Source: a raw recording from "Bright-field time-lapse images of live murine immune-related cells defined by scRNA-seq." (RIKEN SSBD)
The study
The depositors filmed single live mouse cells in bright field, then isolated each with an automated cell picker and assigned its type by single-cell RNA sequencing. One set covers three cell lines (T cell, leukemia, hematopoietic progenitor); the other covers primary blood CD4+ T, CD8+ T and B cells.

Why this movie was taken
It is one recording of many in a collection pairing the live appearance of cells with a sequencing-defined type; it was not chosen for a particular event. This cell was typed as the T cell line; the three lines were apparently imaged as a mixture (inferred from the file name). Greyscale transmitted light, one focal plane, Nikon Ti2-E, 20x objective. There is no fluorescent marker: brightness is optical contrast and depends on focus. 30 frames, 1 min apart, 0 to 29 min. Single panel, 32 x 32 µm, enlarged 4x from 100 x 100 pixels (0.08 µm per pixel as shown), so fine detail is limited; contrast is fixed. The crop appears re-centred on the cell in each frame, so travel cannot be read. No treatment, stimulus or control is recorded; medium, temperature and substrate are unknown.

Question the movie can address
What do the outline, size and internal texture of this cell look like over 29 minutes, and does any of it change?

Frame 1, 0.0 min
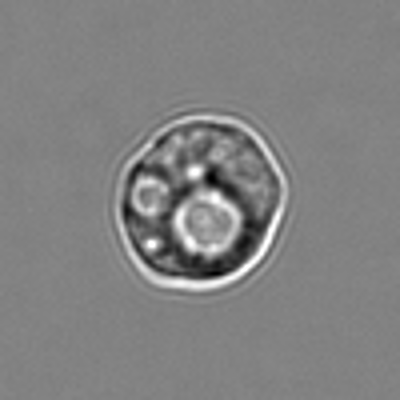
This is one mouse T-cell-line cell, about 13–14 µm across, a size typical of a cycling lymphoid line rather than a small resting T cell. In such cells an actin cortex under the plasma membrane sets the outline, a large nucleus normally fills most of the interior, and mitochondria, endosomes, lysosomes and lipid droplets crowd the remaining cytoplasm. Nothing is labelled or knowingly stimulated, so the recording asks how shape and organelles behave at baseline over half an hour.

The cell now looks intact and weakly polarised at most: its border is continuous, rounded with gently flattened sides, and it extends no obvious lamellipodium, uropod or blebs. Its interior is unusually vacuolated; three other cells of this line filmed the same way show no comparable rings. A round compartment about 5 µm wide sits off-centre, with a second of about 3 µm near the membrane. Their rims are bright inside and dark outside, the reverse of the cell's own edge, so both probably hold contents less refractile than cytoplasm, as swollen endosomes, lysosomes or macropinosomes would. A nucleus is a weaker candidate for the larger one: it would be small for this cell, and in HeLa cells nucleoplasm differs only slightly from cytoplasm in refractive index (PMC8816383). The mottled region on the opposite side is a plausible nucleus, pushed aside. Two compact bright bodies of about 1 µm may be small vesicles, lipid droplets or dense granules. Vacuolation can reflect active fluid uptake or stress, and one frame cannot separate these.

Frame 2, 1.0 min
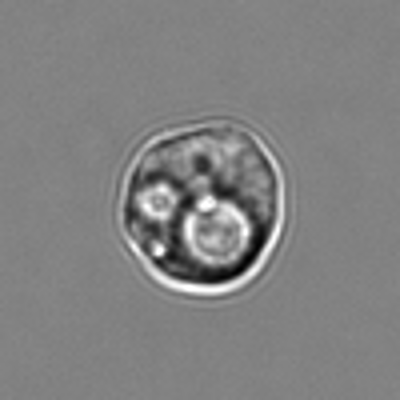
The cell is remodelling its cortex gently while its organelles keep moving inside it. The shallow dent in the border beside the smaller vacuole has filled out and the far side, over the mottled region, has flattened, with no bleb or lasting protrusion. Local shifts in actomyosin tension would probably produce this within a minute.

Both large round compartments persist at about the same outer size and spacing, so neither has fused, emptied or swollen. A refractile body now touches the larger one's rim. It may be the granule that lay just outside, carried about 1.5–2 µm, a distance motor transport or cytoplasmic flow easily covers in a minute. It could instead be another body coming into focus, since a dark spot now lies near the granule's old position. Contact alone does not show fusion. The larger compartment's contents look more mottled, perhaps through focus, so a nucleus is still not excluded.

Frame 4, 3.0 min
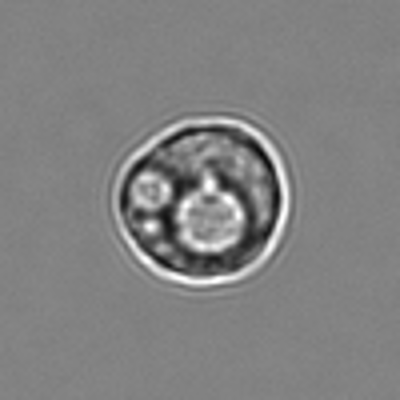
The cell keeps reshaping its cortex in brief, reversible ways while its large compartments hold their arrangement. At 2 min the border beneath the larger compartment dips inward, then fills out by 3 min as a flatter stretch forms near the smaller vacuole. This would fit actomyosin tension shifting around the cortex, with no sign of stable polarity or net swelling.

The two round compartments stay about 5.3 µm apart, but the granule near the border moves roughly 1 µm closer to the smaller one over two minutes. In-plane rotation of the whole cell cannot produce that, so the granule either moves through the cytoplasm or shifts in projection as the cell rolls slightly; the movement is too slow and brief to separate motor transport from drift. The refractile body at the larger compartment's rim has stayed there, changing from a spot to a short wedge; it may be tethered, but nothing shows fusion.

The mottled region now curves around the larger compartment like a crescent, modestly favouring a nucleus indented by a vacuole.

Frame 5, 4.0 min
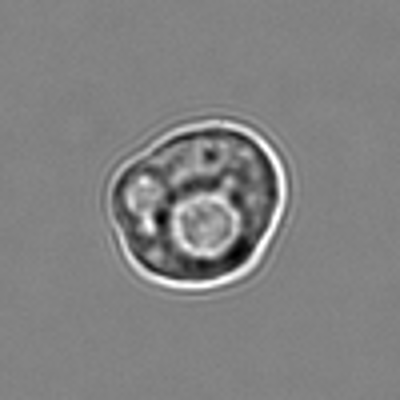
The cortex is drawing in on both sides of the smaller compartment, so that end of the cell now stands out as a broad lobe about 6–7 µm across. Overall size barely changes and the lobe contains organelles, which fits uneven actomyosin tension better than swelling or a bleb of bare membrane. The opposite flank beside the larger compartment also flattens. This could be an early polarity axis, but one minute cannot show that it lasts.

The two round compartments remain about 5.5 µm apart. The granule near the border closes another 0.7 µm or so and now touches the smaller one as a short streak; docking is possible, fusion is not shown.

The wedge is gone from the larger compartment's rim, which weakens my tethering suggestion. It may have slid about 1.6 µm to a fainter spot nearby, or left focus. A compact dark spot now sits in the mottled crescent, perhaps a nucleolus, perhaps a defocused granule.

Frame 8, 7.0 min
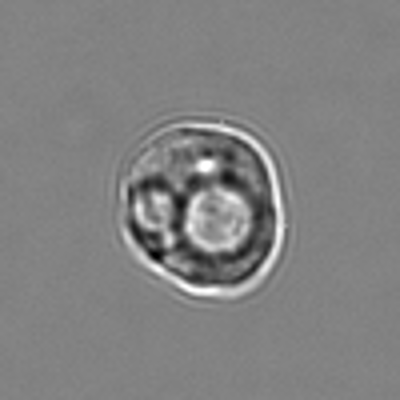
The cell has relaxed the lobe it formed at 4 min, so that lobe was a transient deformation of the cortex rather than a lasting polarity axis. By 5 min the flank below the smaller compartment has straightened, and by 7 min the dent above it has filled out with pale, organelle-poor cytoplasm. Actomyosin tension has probably shifted around the cortex; a very shallow bleb is possible at the filled dent, but no membrane clearly detaches. The cell stays 13–14 µm across.

The two round compartments keep their sizes and lie 5.1–5.4 µm apart, while the line joining them swings by up to about 18°, so they turn largely together. The granule I thought might be docking separates from the smaller compartment by 5 min and nears it again by 7 min, which argues against firm docking. The dark spot in the crescent shifts toward the border by 6 min, weakening the nucleolus reading. A bright body stands just above the larger compartment's rim at 5 min, dims at 6 min, and at 7 min a bright body lies about 2.3 µm further round the same side. This is probably one granule carried around the compartment while passing out of focus, but a second granule coming into focus is possible.

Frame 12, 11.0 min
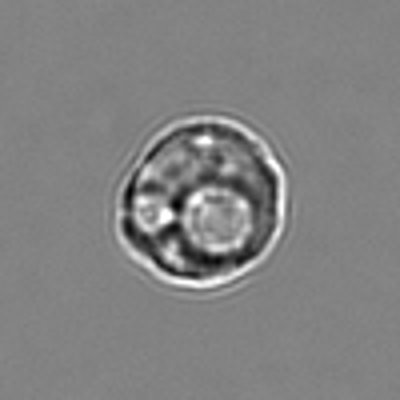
The cell keeps flexing its cortex while refractile organelles travel through its cytoplasm. The flank above the smaller compartment stays full, with a pale edge at 9 min, then rounds off by 10 min. By 11 min shallow dents again lie on both sides of that compartment, a weaker version of the 4 min lobe. Such recurrence would fit tension fluctuating around a local feature, perhaps the compartment lying close to the cortex. The cell stays about 13 µm across.

The bright body moves about 2 µm outward from the larger compartment in four minutes, with a sideways excursion at 9 min, and ends just beneath the border. This net speed, about 0.5 µm/min, could reflect intermittent transport or cytoplasmic flow. Another refractile body sits on the smaller compartment's inward-facing rim at 10 and 11 min; attachment is possible, identity is uncertain.

Both compartments keep their sizes and stay 5.0–5.5 µm apart, the larger staying round as the cortex deforms. The mottled crescent narrows to about 2 µm, which weakens my reading of it as the nucleus.

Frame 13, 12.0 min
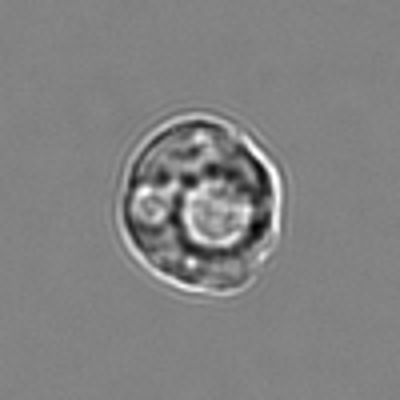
The cell has shifted its cortical deformation to the opposite flank. The dents beside the smaller compartment have smoothed out, while the border next to the larger one has flattened and drawn in slightly, with a discontinuity at each end. Just past the lower discontinuity the cortex bulges: cytoplasm between the larger compartment and the membrane thickens from about 2 to nearly 4 µm and looks pale and organelle-poor. Local contraction pushing cytoplasm into a softer neighbouring stretch could explain this, perhaps as a shallow bleb, though focus may exaggerate the breaks in the border.

Both compartments keep their sizes and stay about 5.1 µm apart, so the bulge is not caused by swelling of either. The bright body on the smaller compartment's inward rim fades, leaving a faint streak at that rim's upper end; it may have slid along the rim and out of focus, so detachment is not shown. A separate spot on the outer rim, already faintly present, is now the brighter of the two. Several compact dark bodies now line the larger compartment's upper side, either gathered granules or organelles changing focus. The granule beneath the upper border dims but stays in place.

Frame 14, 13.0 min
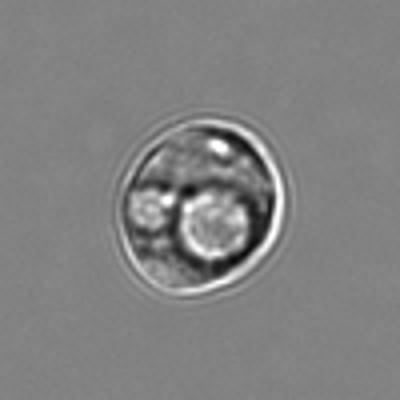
The cell has undone the cortical deformation of 12 min within a minute. Both breaks in the border are gone, the flattened flank beside the larger compartment has rounded out, and the bulge below it has become a straighter slope. The cytoplasm there thins from nearly 4 to about 2 µm, while a pale, organelle-poor patch now lies below the smaller compartment. Cytoplasm was probably displaced sideways as tension redistributed, so any bleb was brief; rotation or a focus shift could contribute.

The two compartments keep their sizes and stay about 5.1 µm apart, although the line joining them turns by roughly 10°. A bright body sits on the smaller one's inward rim again, close to the faint streak of 12 min, while the outer-rim spot fades. The simplest reading is that one granule stayed near the inward rim and returned to focus, which keeps loose attachment possible.

The row of dark bodies has largely blended into a smooth band, which argues against a stable gathering of granules. Above it lies a finely textured cap about 4 µm deep, a possible nucleus but without a clear envelope.

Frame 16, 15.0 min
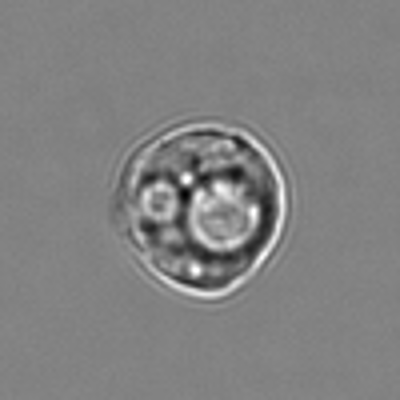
The cell probably pushed out a shallow, organelle-free protrusion beside the smaller compartment. By 14 min the flanks above and below that compartment have straightened, with small kinks at their far ends, repeating the lobe of 4 and 11 min. By 15 min these have rounded out, and a faint margin about 1–2 µm wide lies outside the inner edge there. Contraction raising pressure against a softer stretch of cortex could drive a bleb, with the inner edge marking cortex left behind. A thin actin-driven ruffle or local defocus would look similar.

The two compartments keep their sizes and stay about 5.2–5.4 µm apart, though cytoplasm now separates the smaller one from the outer margin. The bright body leaves its rim by 14 min, then barely moves relative to it, again arguing against firm attachment. The granule beneath the upper border fades while another bright spot sharpens near the lower border; focus could explain both. The larger compartment's upper rim becomes uneven, perhaps from overlapping organelles, without evident fusion.

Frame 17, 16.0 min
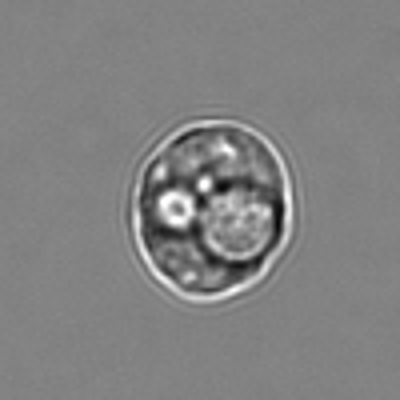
The cell has resolved the two-layered margin beside the smaller compartment into one continuous, smooth border, with 1–1.5 µm of organelle-poor cytoplasm behind it. The compartment has not returned to the cell edge, which fits a bleb whose membrane was stabilised by a new actin cortex. In other cells a bleb expands for about 10–30 s before a cortex reforms and then retracts over 1–2 min (PMC4632591), so much of that cycle could fall between two frames here. A refocused edge remains possible. The opposite flank below the larger compartment draws in slightly, and the outline becomes a smooth oval of about 12.7 by 14.5 µm.

Both compartments roughly keep their outer sizes and lie about 5.0 µm apart, with almost no turning. The smaller one's rim becomes brighter and thicker around a narrower centre, while the larger one's rim loses much of its contrast and its interior looks evenly granular. These opposite changes suggest that the cell has tilted, leaving the two at different heights relative to the focal plane, not that either is emptying or filling. The granularity could be overlying cytoplasm and is weak evidence for chromatin.

The bright body keeps its place relative to the smaller compartment, now for a second minute, so loose tethering is possible.

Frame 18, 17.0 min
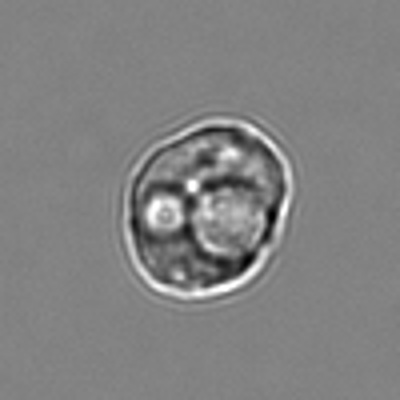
The cell is deforming its cortex again: the smooth oval of 16 min becomes oblique, with the border above the smaller compartment flattened to slightly concave. Beside the larger compartment the border draws in and ends in a small break, partly repeating the 12 min deformation. Recurrent contraction there is plausible, though focus can exaggerate the break.

The two compartments stay about 5.2 µm apart while the line joining them turns by roughly 8°. The bright body between them largely turns with them, for a third minute, but refractile bodies near the upper and lower borders do not; the upper one even shifts the opposite way. The interior therefore shears rather than the whole cell simply rotating in the plane. The central group may share cytoskeletal tethers or a stiff patch of cytoplasm.

The smaller compartment moves slightly nearer the edge, leaving about 1 µm of cytoplasm. The granule above it disappears, probably out of focus. The larger compartment's rim stays faint while its granularity softens within a minute, so that texture remains weak evidence for chromatin.

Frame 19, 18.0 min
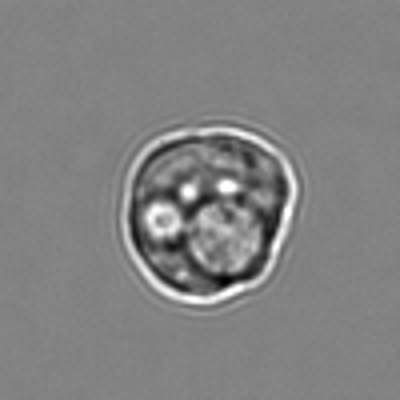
The cell shifts its cortical deformation from above the smaller compartment to the border around the larger one. The concave upper flank has filled out, while the border beside the larger compartment straightens and a shallow dent forms just below it. That compartment moves about 1 µm toward the dent, thinning the cytoplasm there from about 2 to under 1 µm, yet it stays round. It therefore seems stiffer than the cortex bending around it, as a turgid vacuole or a nucleus would be. Contraction may be drawing the border in, or internal flow may be pushing the compartment outward.

The two compartments stay about 5.1 µm apart as the line joining them turns back by about 9°. The bright body keeps its place beside the smaller one but does not follow the larger, so any tether probably links only those two, narrowing my 17 min suggestion of a shared group. The refractile body that lay beneath the upper border at 17 min travels inward by over 2 µm and closes about 1.4 µm of its distance to the larger compartment, even though that compartment is moving away from it. Motor transport or inward flow could carry it that far in a minute. The larger compartment's contents look mottled again, still weak evidence for chromatin.

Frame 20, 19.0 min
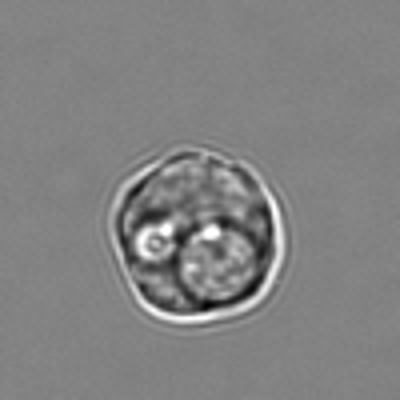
The cell has moved its cortical deformation away from the larger compartment to the opposite, upper border. The dent and straight flank around that compartment have rounded out, while a faint, low dome about 5–6 µm wide rises between kinks at the upper border. Internal pressure against a softened patch of cortex could drive a shallow bleb there, though defocus could also fade the edge. The cell stays about 13.7 µm across.

The two compartments stay about 5.2 µm apart without turning, but both refractile bodies shift roughly 1.6–1.8 µm toward them. One now touches the smaller compartment's rim and the other overlaps the larger one's. Such parallel movement suggests shared cytoplasmic flow or the cell rolling slightly, rather than separate motor-driven trips. The first body's distance from the smaller compartment halves, which weakens the tether I proposed.

The textured cap above now forms a broad dome about 5 µm deep, free of refractile organelles. This modestly favours the nucleus lying there, but no envelope is resolved, and the larger compartment's persistent mottling keeps the alternative open.

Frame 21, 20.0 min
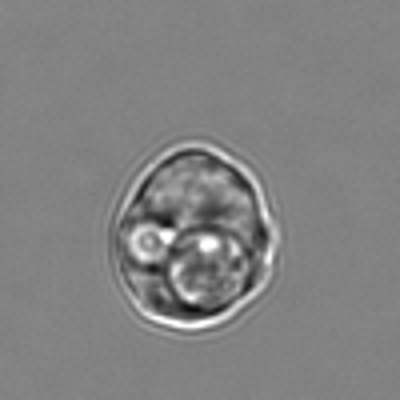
The cell has absorbed the low dome at its upper border into a smooth, rounded pole and lengthened along that axis, from about 13.7 × 14 to 12.9 × 14.8 µm. The kinks are gone and the finely textured cap fills the pole to nearly 6 µm deep. Squeezing at the flanks may have pushed this region outward beneath a re-formed cortex, as suggested at 16 min; refocus of the faint edge could contribute. Beside the larger compartment the border now draws in above a small bump about 3 µm wide and straightens below it, a third deformation at this flank, possibly a new shallow bleb.

The two compartments stay about 5.2 µm apart and turn by about 5°. One refractile body is wedged between them, while the other lies about 0.5 µm further inside the larger one's outline, either within it or overlapping it in depth. The larger compartment now looks about 6 µm wide, against 5.7 µm at 18 min, but its bright rim is at its faintest so far and its contents are patchier. A change in height relative to the focal plane explains this better than swelling, although slight flattening as the cell is squeezed is possible. The cap's persistence without refractile organelles again modestly favours the nucleus there.

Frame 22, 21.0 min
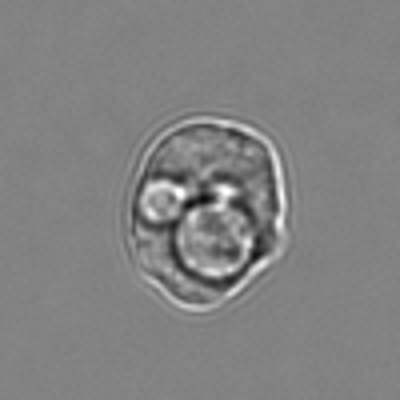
The cell is narrowing and lengthening for a second minute, to about 12.4 × 15.5 µm, as its cortex draws in around the lower end. Border flanking the larger compartment there turns straight to concave on both sides, leaving a tapered, rounded tip. Cytoplasm beneath that compartment thickens to nearly 2 µm, and the opposite pole broadens with one squarer shoulder. Contraction around the lower flanks, displacing cytoplasm toward both ends, would fit. The flank bump persists with a kink above it, so it outlasts several earlier deformations, but two minutes do not establish polarity.

The two compartments keep their sizes and stay about 5.2 µm apart while the line joining them turns roughly 15°. The refractile body that lay inside the larger one's outline now sits just outside its rim, about 2 µm away, favouring overlap in depth over enclosure; release from inside is not shown. The other body keeps to the smaller compartment's rim, reviving possible tethering there.

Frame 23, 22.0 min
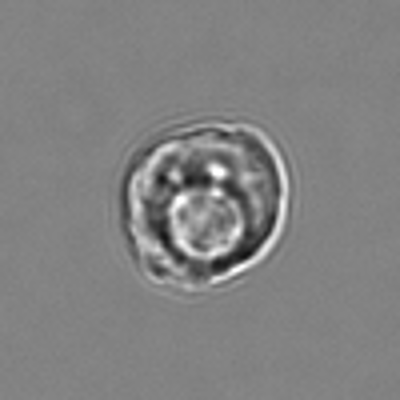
The cell abruptly shortens and rounds up, ending the elongation that began at 20 min. Its long dimension falls from about 15.5 to 13.3 µm while its width stays near 12.8 µm, and the tapered tip and flank bump disappear, so neither marked lasting polarity. The smaller projected area could mean that the cell thickened vertically or rolled; it does not establish volume loss. A second contour now lies about 1–1.5 µm inside the upper border, with folds along the smaller compartment's flank. Cortical contraction with shallow blebbing could produce these layers, as could overlapping membrane folds seen after a roll.

The smaller compartment's ring is lost for the first time, while the larger one's rim regains its contrast. Such a reversal of focus fits a roll, so the smaller one most likely left the focal plane; collapse or release to the outside is possible, but the larger compartment, still round and about 6 µm wide, has not grown as simple fusion would predict. Both refractile bodies persist above the larger rim about 3.3 µm apart; the one that sat on the smaller compartment's rim is dimmer but barely displaced relative to the larger compartment. The finely textured cap has given way to curved bands, which weakens my reading of it as the nucleus.

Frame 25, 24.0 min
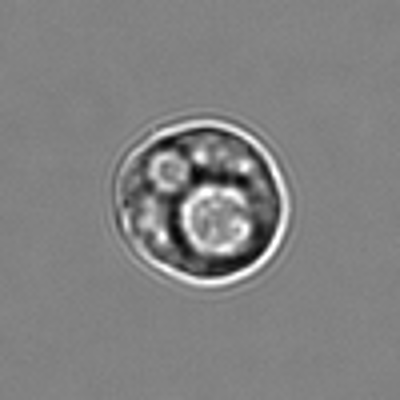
The cell smooths the folded cortex of 22 min and settles into a nearly round shape, about 13.1 × 13.5 µm. By 23 min the inner contour beneath the upper border has gone, leaving flattened flanks and a layered margin beside the smaller compartment; by 24 min a mostly single, rounded border replaces them. More even cortical tension, with any shallow blebs re-absorbed, would fit; refocus may sharpen the edge.

The smaller compartment reappears as a partial arc near the border at 23 min and a full ring, still about 3 µm wide, at 24 min. This argues against the collapse or release I allowed for at 22 min; it probably left the focal plane as the cell rolled. The line joining the two compartments turns roughly 17° in the last minute, while they lie 5.1–5.6 µm apart.

Two refractile bodies above the larger compartment stay about 3.4 µm apart, so they probably move together. A body about 1 µm wide now interrupts that compartment's rim opposite the smaller one: a docked or overlapping vesicle is possible, but neither fusion nor budding is shown.

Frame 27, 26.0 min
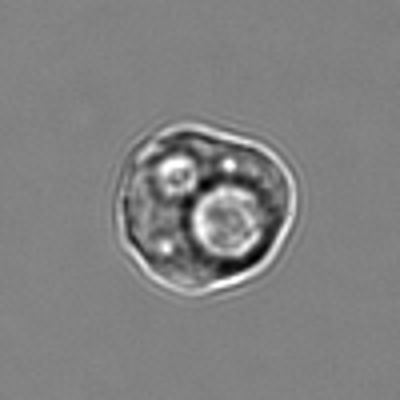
The cell has lost the even rounding of 24 min and flexes its cortex again. By 25 min the border flattens into several facets, and by 26 min the upper border is slightly concave while the flank beside the larger compartment has straightened. A faint second margin, about 1–1.5 µm deep, forms beside the smaller compartment, resembling the possible bleb of 15 min. Contraction elsewhere could drive cytoplasm into that softer stretch, though an overlapping fold or defocus could look similar. The cell widens only slightly, to about 14 µm, so there is no clear swelling.

The two compartments keep their sizes and stay about 5.4 µm apart, turning by only a few degrees, so this reshaping involves little in-plane rotation. One refractile body moves about 1.5 µm along the larger one's upper side, while its partner moves away, then fades. This weakens my suggestion that the pair travels together. The body interrupting the larger compartment's rim is no longer distinct by 25 min, which argues against stable docking. The rim stays incomplete there, but no rupture or fusion is shown.

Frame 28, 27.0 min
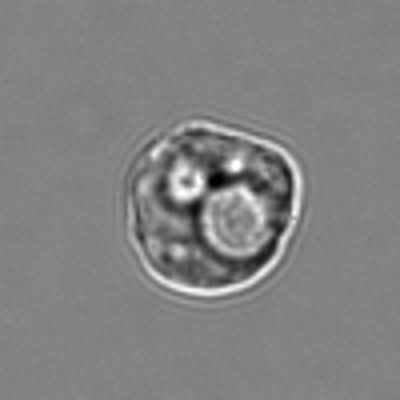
The cell rounds its lower cortex while a new indentation forms beside the larger compartment. The facets along the lower border merge into one smooth arc, and the upper right shoulder becomes squarer. The adjoining flank now dips slightly inward below a small break, a site that has deformed repeatedly. Redistributed actomyosin tension would fit, with little change in overall size.

The double margin beside the smaller compartment persists for a second minute as that compartment moves about 0.6 µm inward, leaving more pale cytoplasm outside it. This modestly favours a real bleb or fold over momentary defocus. The two compartments lie slightly closer, about 5.1 µm apart, with almost no turning.

The smaller ring thickens around a narrower centre while the larger one becomes more evenly granular, as at 16 min; a focal shift again explains this better than emptying or filling. The larger compartment's upper rim looks angular, so it may deform locally or lie under another organelle. The refractile body above it stays in place, while the lower one dims.

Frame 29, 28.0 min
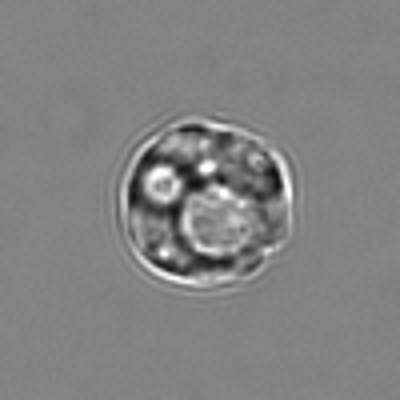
The cell deepens the dip beside the larger compartment into a sharp notch, and just above it the cortex bulges out with a faint edge over pale, organelle-poor cytoplasm. Contraction at the notch driving cytoplasm into a softer neighbouring stretch could form a shallow bleb, much as at 12 min, though an overlapping fold or defocus is possible. A second break appears at the upper shoulder, while the whole cell shrinks only slightly, to about 13.3 × 13.6 µm.

The double margin beside the smaller compartment resolves into one smooth border, and that compartment moves about 1.3 µm back toward it. The larger one shifts the same way, away from the bulge, and they stay about 5.2 µm apart, turning only about 6°. Both refractile bodies roughly follow, so the interior mostly moves together, by flow or a slight roll.

The larger compartment's rim fades toward the bulge, with small bright bodies along its upper side; overlap or focus could explain this, and rupture is not shown.

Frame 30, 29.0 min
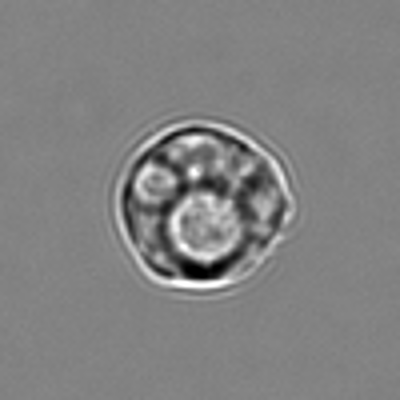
The cell reshapes the notched flank again, ending the movie still intact. The notch of 28 min opens into a straight, oblique stretch of border and the bulge above it shrinks to a blunt corner with a small break, while the upper shoulder smooths and the lower border flattens. Redistributed actomyosin tension would fit, with any shallow bleb partly re-absorbed; the cell stays about 13–14 µm across.

The larger compartment shifts about 1 µm further from this flank, leaving nearly 4 µm of cytoplasm there, and the refractile body above it moves similarly. The smaller compartment moves less; they stay about 5.3 µm apart and turn roughly 6°. The larger rim is again nearly complete, which argues against rupture and favours overlap or focus for its fading at 28 min.

Over 29 minutes, the cortex deforms repeatedly without lasting polarity or clear swelling, and both compartments persist without evident fusion. The larger one keeps a rim of opposite contrast to the cell edge throughout, as the smaller one does whenever it is in focus. This favours a fluid-filled vacuole over a nucleus, though its mottled contents leave that short of proof.

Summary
This mouse T-cell-line cell keeps its outline through a balance between its contractile cortex and internal pressure, and it spends 29 minutes shifting that balance without settling on a direction. The border dents, flattens and bulges locally, usually recovering within one to three minutes. Examples are the lobe at 4 min, the notch-and-bulge deformations at 12 and 28 min, and the double margins at 15 and 26–27 min, which may be shallow blebs. None becomes a rounded bleb like the one that another cell of this line, filmed the same way, clearly forms. The largest change is elongation to about 12.4 × 15.5 µm by 21 min, followed by abrupt rounding with layered, fold-like contours at 22 min and smoothing by 24 min. Fluctuating actomyosin tension probably drives this, though neither actin nor myosin is labelled.

Inside, a compartment about 5–6 µm wide and another of about 3 µm persist with centres 5.0–5.6 µm apart, except at 22 min, when the smaller one drops from view. From 16 to 21 min the larger one's rim fades while the smaller one's stays bright, and at 22 min this reverses; the cell probably tilted and then rolled back. Refractile organelles shift around them, consistent with transport, cytoplasmic flow or slight rolling. The clearest movement carries one body inward from beneath the border to the larger compartment between 16 and 19 min. No fusion, division, lysis or lasting polarity appears.

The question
The movie answers this partly. The outline clearly changes: it is rounded with flattened sides at 0 min, oblique at 17 min, elongated at 21 min, compact and layered at 22 min, and rounded with a blunt corner at 29 min. Projected size shows no sustained trend, staying mostly 13–14 µm across apart from the elongation; one focal plane cannot give volume. The texture is a mottled cytoplasm with two ring-like compartments and a few refractile bodies. The larger ring widens from about 5.3 to 6 µm at 19–22 min and ends near 5.6 µm, but its rim contrast changes too, so real swelling is not shown. Focus and rolling confound many changes in brightness and granularity, especially at 16–22 and 27 min. Both rims have the opposite contrast to the cell edge, so fluid-filled vacuoles are the better reading; a nucleus is not excluded for the larger one, and the nucleus itself is not located. Three other cells of the line show no such rings, so this cell cannot stand for the line.

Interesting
1. The two large compartments keep nearly constant spacing while the line joining them turns and the cortex bends (17–21 min). A shared cytoskeletal cage or stiff cytoplasm could hold them, or they may simply be packed tightly. Constant projected spacing is fairly certain; tethering is speculative. Three-dimensional imaging with tubulin or vimentin labels, then depolymerisation, would test it.

2. The larger compartment stays largely round as the border closes on it at 18 min, as a turgid vacuole would; a stiff nucleus is less likely. Roundness is fairly clear, identity only probable. A live DNA dye, LysoTracker and fluid-phase dextran would separate nucleus, acidic organelle and macropinosome. If it is a vacuole, blocking PIKfyve, which enlarges lysosomes and vacuolates other cells (PMC11171791), in neighbouring cells would offer a comparison.

3. The flank beside the larger compartment deforms repeatedly (12, 17, 18, 20 and 27–28 min). A weak cortical patch or local contraction could explain this; confidence is low because the cell may roll. LifeAct and myosin imaging, with and without blebbistatin, would test it.

